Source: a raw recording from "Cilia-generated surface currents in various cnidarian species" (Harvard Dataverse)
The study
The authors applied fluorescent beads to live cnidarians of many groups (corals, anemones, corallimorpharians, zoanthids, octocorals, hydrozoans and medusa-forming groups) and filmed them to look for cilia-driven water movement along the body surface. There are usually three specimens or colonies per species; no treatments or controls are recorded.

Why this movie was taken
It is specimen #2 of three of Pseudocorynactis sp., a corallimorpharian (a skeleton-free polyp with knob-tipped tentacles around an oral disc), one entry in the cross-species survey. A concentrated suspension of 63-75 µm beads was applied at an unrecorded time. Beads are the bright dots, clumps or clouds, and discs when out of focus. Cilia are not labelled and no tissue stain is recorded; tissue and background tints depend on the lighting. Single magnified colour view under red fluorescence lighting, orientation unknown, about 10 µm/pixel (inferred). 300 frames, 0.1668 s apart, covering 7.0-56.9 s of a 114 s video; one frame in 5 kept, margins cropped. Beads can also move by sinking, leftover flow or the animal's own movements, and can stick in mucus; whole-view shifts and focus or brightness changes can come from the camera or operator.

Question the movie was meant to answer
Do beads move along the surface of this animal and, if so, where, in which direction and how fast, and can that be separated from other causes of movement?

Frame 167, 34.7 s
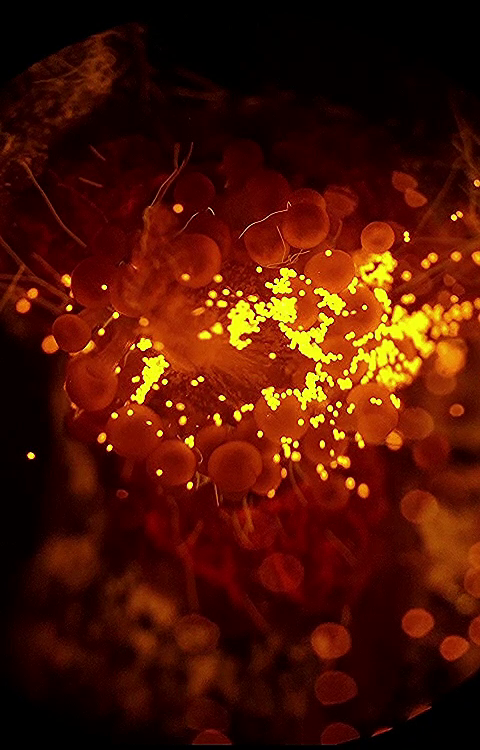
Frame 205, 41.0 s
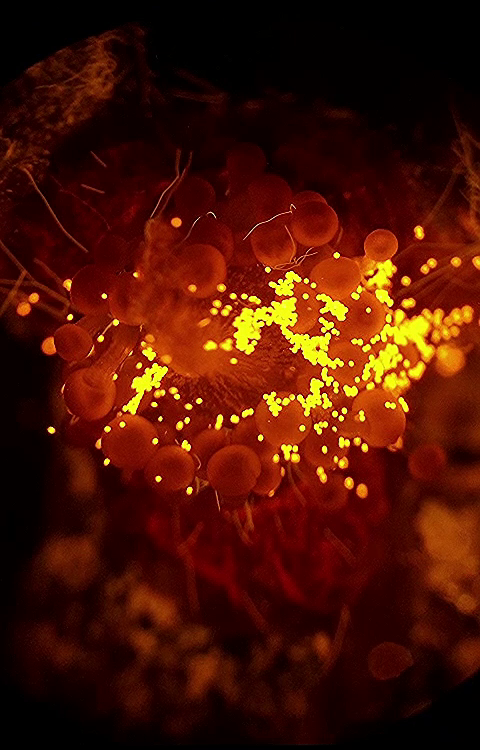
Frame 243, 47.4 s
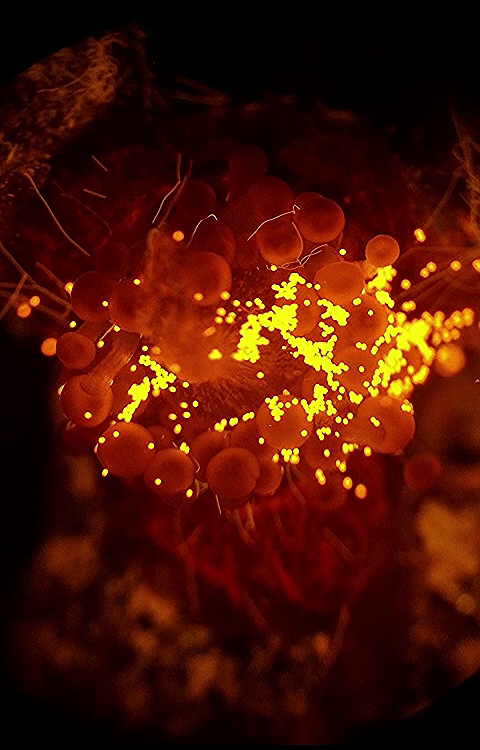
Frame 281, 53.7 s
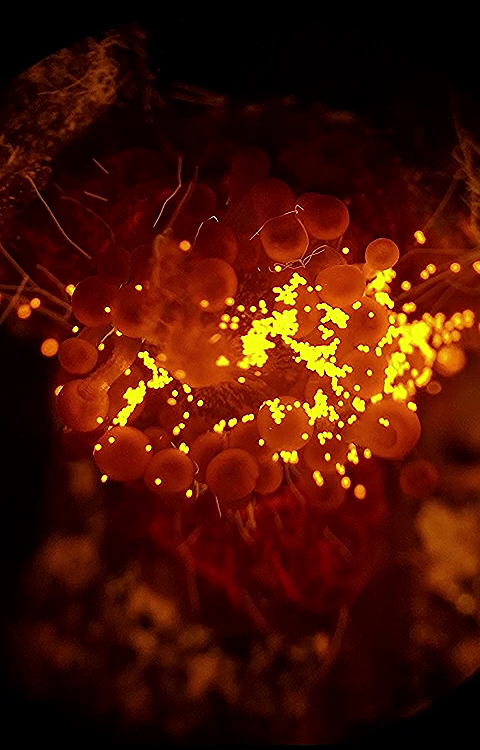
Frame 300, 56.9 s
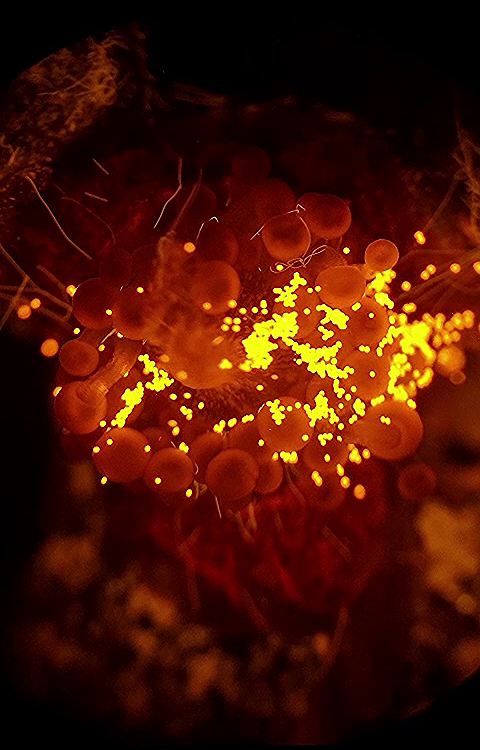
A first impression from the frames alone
One bead shuttles out and back beside the mound for about 28 s instead of being cleared. The notes follow one bead out, back (about 36-41 s), out (to 47 s), back (about 49.7-53.7 s) and out again to the end, while the clump beside it moves 0.04-0.1 mm. Paths are 0.2-0.5 mm at 0.05-0.09 mm/s. Two to three traversals suggest a full cycle of roughly 12-13 s, so this looks more like a trapped orbit than random reversals. Neither rolling downhill nor flexing tissue brings a bead back twice. Inference: a standing ciliary eddy beside the mouth that retains particles rather than sweeping them off. The alternative is a slow oscillation of the ambient water.

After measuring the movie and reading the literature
Beads circle repeatedly beside a polyp's central mound
On a living coral-like polyp, one plastic bead went out and back about twice beside the central mound, and other beads nearby did the same out of step with it, as if caught in a small patch of circulating water that the animal's cilia probably, but not provenly, drive.

Two tests this claim needs cannot be run: arresting the cilia, and viewing the loop from the side. The cause is therefore inferred, and the shape of the path is known only in projection.

What is seen is clear. One bead peels off a clump over frames 130-141 and is followed without a gap to frame 300. It turns four times, at 35.9, 41.4, 49.2 and 53.5 s: about two cycles of 12-13 s. Legs are 0.17-0.43 mm at mean speeds of 0.04-0.08 mm/s. Mound beads deviate 0.55-1.3 px from smooth drift, this one 10.9 px. The path does not close: turning points shift 0.11-0.15 mm per cycle and the excursion shrinks, so 'trapped orbit' is too strong.

The bead has company. In this movie 12 of 38 moving tracks reverse at least twice and 3 at least four times. They are out of step: radial-velocity correlations among pairs have median 0.00, with 0 of 25 above 0.5, although bead 34 runs partly with bead 492 (+0.34) while bead 32 runs against it (-0.64). Shared water motion, flexing or camera movement would put neighbours in step. Suspended beads far away drift one way until about 44 s, which covers the first two reversals only; by the later two the far field is nearly empty.

The place is less certain here. In the main movie reversals are no commoner inside the chosen ring (9 of 28) than outside (3 of 10), and 8 of 9 lie in the lower half, so a patch is shown, not a ring. Specimen 1 is stronger: 18 of 44 inside, 0 of 17 outside, on all four sides, one track reversing eight times. Specimen 3 has no track with four reversals among 49. Beads are sharper on the inward leg in 11 of 15 tracks in specimen 1, but in only 3 of 7 here and 1 of 4 in specimen 3, which hints at different heights for the two legs.

The best account is localised recirculation (about 80%), mainly ciliary (about 65%). Cilia lifting dense beads that gravity returns, or a wake from passing water, are not excluded.

The source paper gives Pseudocorynactis mainly mouthward currents, and notes isolated mouth areas in relatives and turning particles in Fungia; no recirculation for this animal in the passages read, and its figures were unavailable. The nearest paper, on black corals, maps ciliary vortices of similar size at mouths. What is left as new is a corallimorpharian case, in two of three specimens, with individual beads making repeated passes.

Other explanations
1. Slow ambient oscillation. For: cannot be checked directly after about 44 s. Against: median pair correlation 0.00 (25 pairs), one-way far drift through the first two reversals. 4%.
2. Tissue flexing or camera motion. Against: mound and disc beads smooth to 0.55-1.3 px. A whole-view shift in specimen 1 at 11-16 s did produce false simultaneous reversals; subtracted in checks. 2%.
3. Identity swaps. About 2% for bead 492; higher among crowded, blurred beads in specimens 1 and 3.
4. Cilia one way, gravity the other. For: outward slower for bead 492; the source says beads are dense; orientation unknown. Against: inward faster in only 3 of 7 tracks here. Not excluded. 15-20%, and may act together with the favoured account.
5. Wake or eddy from through-flow past the mound. For: far water drifts about 20 px/s early. Against: specimen 2 reversals continue after the drifting beads are gone, and specimen 1 reverses on all four sides. But loss of drifting beads does not prove the water stopped. 10%.
6. Mucus tether. Against: several beads, differing phases, no strand seen. 3%.

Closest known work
Nearest: PMC13319206 (opened). Black corals have ciliary vortices of 0.53 mm between mouth and neighbouring polyps and 0.25 mm at the mouth opening; flow goes up to the mouth and then laterally. Same: hexacoral, mouth-associated circulation, size near the 0.2-0.4 mm legs here. Differs: different order, side view, vortices mapped by flow imaging. What is left as new: a corallimorpharian, repeated passes of individual 63-75 µm beads beside the mound, and cycle times.
PMC7200650 (opened): Porites ciliary vortices 0.2-0.5 mm that vanish when cilia are suppressed; not around a mouth cone.
PMC13111671 (opened; source): toward-mouth currents and isolated mouth compartments; no orbit measured in the passages read.
Shapiro et al., cited in these, not opened.

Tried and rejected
Identity swap for bead 492: rejected. Ambient oscillation: far-field kymographs cover only the first two reversals; late far field is empty, so the phase test carries the second cycle. Bead 517, left of the animal, turns at 31 and 39.5 s, not in time with bead 492. Closed orbit: not supported in disc or mound frame. A full ring in the main movie: not shown; claim narrowed. Localisation in the main movie: chosen ring 9/28 in vs 3/10 out, no difference; 11/32 vs 1/6 with the hole filled, too few to decide. Focus as height: majority in specimen 1, minority in specimens 2 and 3, rarely opposite.
Projection and excerpting: the view is a two-dimensional projection, so a tilted loop, a vertical roll and a back-and-forth path at one height look alike; true shape is unresolved, and apparent inward and outward may include vertical motion. One frame in 5 was kept, but steps of at most 2.5 px at 6 frames/s cannot alias a 12 s cycle. The excerpt ends at 56.9 of 114 s, so only about two cycles can be counted and later escape is unknown. No averaging was used to make the tracks beyond light smoothing.

